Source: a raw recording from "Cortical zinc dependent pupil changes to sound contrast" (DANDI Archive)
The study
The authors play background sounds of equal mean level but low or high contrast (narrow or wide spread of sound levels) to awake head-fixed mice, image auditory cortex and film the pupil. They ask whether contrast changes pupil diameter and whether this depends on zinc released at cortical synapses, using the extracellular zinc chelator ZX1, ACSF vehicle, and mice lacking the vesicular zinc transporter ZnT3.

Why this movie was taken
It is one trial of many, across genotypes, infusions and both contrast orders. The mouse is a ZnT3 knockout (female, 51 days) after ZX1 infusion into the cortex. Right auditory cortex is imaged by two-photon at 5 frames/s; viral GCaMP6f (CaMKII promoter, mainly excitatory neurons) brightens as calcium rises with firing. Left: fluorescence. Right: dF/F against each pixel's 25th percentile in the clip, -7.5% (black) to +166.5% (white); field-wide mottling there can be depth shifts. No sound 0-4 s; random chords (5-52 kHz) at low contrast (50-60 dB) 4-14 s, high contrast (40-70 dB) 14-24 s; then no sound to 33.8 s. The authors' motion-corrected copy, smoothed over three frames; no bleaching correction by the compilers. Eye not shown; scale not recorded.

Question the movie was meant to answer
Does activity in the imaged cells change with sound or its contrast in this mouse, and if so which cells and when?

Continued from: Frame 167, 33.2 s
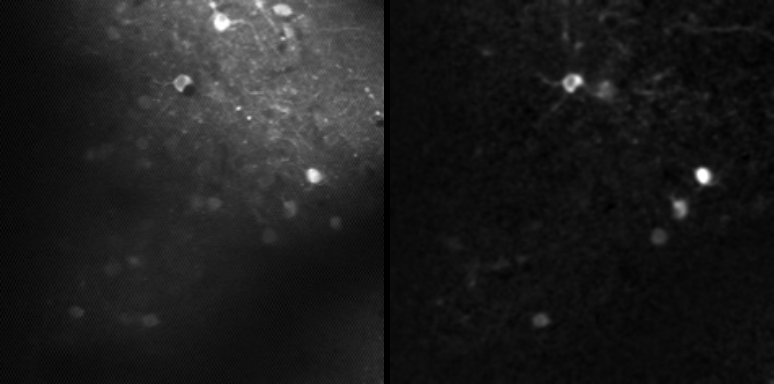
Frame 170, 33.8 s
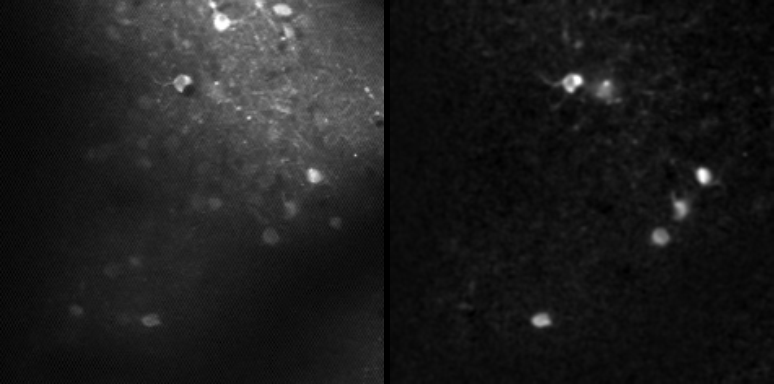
Several excitatory neurons gain calcium as the recording ends, almost 10 s into silence. The round soma below the margin neuron's neighbour and a soma far down in the dim tissue are weakly raised at 33.2 s and brighten steadily to 33.8 s, and the blurred body in the bright tissue climbs with them. Because nearby somata keep their places, continued spiking is the likelier cause, but the deepest soma also changes outline as another dim cell beside it weakens, so a slight tilt may contribute.

The neuron against the vessel-like gap keeps a bright soma while its lower dendrites fade, probably because thin processes clear calcium faster. The soma just below the margin neuron peaks near 33.4 s and then dims, and the margin neuron begins to lose calcium too. Cells thus rise and fall on staggered schedules.

This ending supports sparse spontaneous firing. The pupil, recorded with the trial, averages 98% of its pre-sound size at 32-34 s, so dilation does not accompany it. The somatic activity does not exclude a sound effect in individual cells, which would need repeated trials to detect.

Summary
Excitatory neurons integrate thalamic and local input; spikes admit calcium, which GCaMP6f reports with a lag. Here two signals part company. A few somata fired on separate schedules, with silent stretches at least as active as sound: three brightened together at 2.8-3.2 s, before the chords; a triangular cell rose at 5.8-6.8 s; a deep soma rose from 14.0-14.4 s and peaked near 23.8 s; the far-edge dendrites brightened at 16.4-16.8 s and again, with their soma, at 18.4-19.4 s; the strongest sustained firing followed in silence, in the margin neuron from 26.0 s, then others to 33.8 s. The neuropil between them behaved differently. It did not rise at low-contrast onset, sank to a low near 9 s, rose about 5-8% across the patch at the step to high contrast, surged again near 17.0 s, climbed to about 24.0 s and then dropped. Depth shifts near 1.2, 5.6, 15, 19 and 30.5 s swapped cells in and out of the plane, so only rises with stable landmarks count.

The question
Yes for the neuropil, not clearly for somata. The neuropil rise at 14.0-14.4 s and fall at 24.0-24.6 s occur with stable landmarks. In two other mice's low-to-high trials the neuropil also rose at the step; in three high-to-low trials it rose little or fell at that time. Greater sound-driven input is the likely cause, though the pupil, recorded with the trial, widened in parallel, from 74-76% of its pre-sound size at 8-14 s to 116% at 20-22 s, so arousal is confounded. Among cells, the best contrast candidates are the deep soma rising from 14.0-14.4 s and fading after 24 s, and a blurred body at the far edge that climbs from just after the step to about 17 s and again from 21.6 s; the far-edge neuron is weaker, firing over 2 s after the step and during movement. No coordinated somatic response follows sound onset, step or offset, and bursts without sound show that timing alone proves nothing. The neuropil step in a ZnT3 knockout shows it does not require vesicular zinc, but one trial cannot measure how zinc or arousal changes its size.

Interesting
1. Across 2 s bins, neuropil in the main bright and dim areas follows pupil size (correlation roughly 0.7-0.8 in this single trial). High contrast may drive cortex directly, raise arousal which then drives cortex, or both. Confidence is high that the neuropil stepped, low about the route. Trials sorted by pupil change, with frame-by-frame pupil and locomotion, would separate these.

2. The margin neuron may favour silence. Its soma burst before the chords, ran down during them, and fired strongly from 26.0 s. Chords could suppress it through inhibition, or it could simply fire in slow bouts. Confidence is low: sound came once. Repeated trials with sham-sound periods, then interneuron silencing, would test this.

3. That neuron's ring filled within about half a second, below the raw display limit, and its soma at rest has no dark centre, so GCaMP6f is probably partly nuclear. In other work, GCaMP in nuclei after long expression went with wider, slower transients (PMC9699699), which could lengthen its decays. It did not simply plateau: its rim sagged to about 29.0 s and rose again, dipped at 31.8 s and recovered, so renewed spiking is likely. Confidence is moderate. Targeted electrical recording and an indicator kept out of the nucleus would distinguish these.

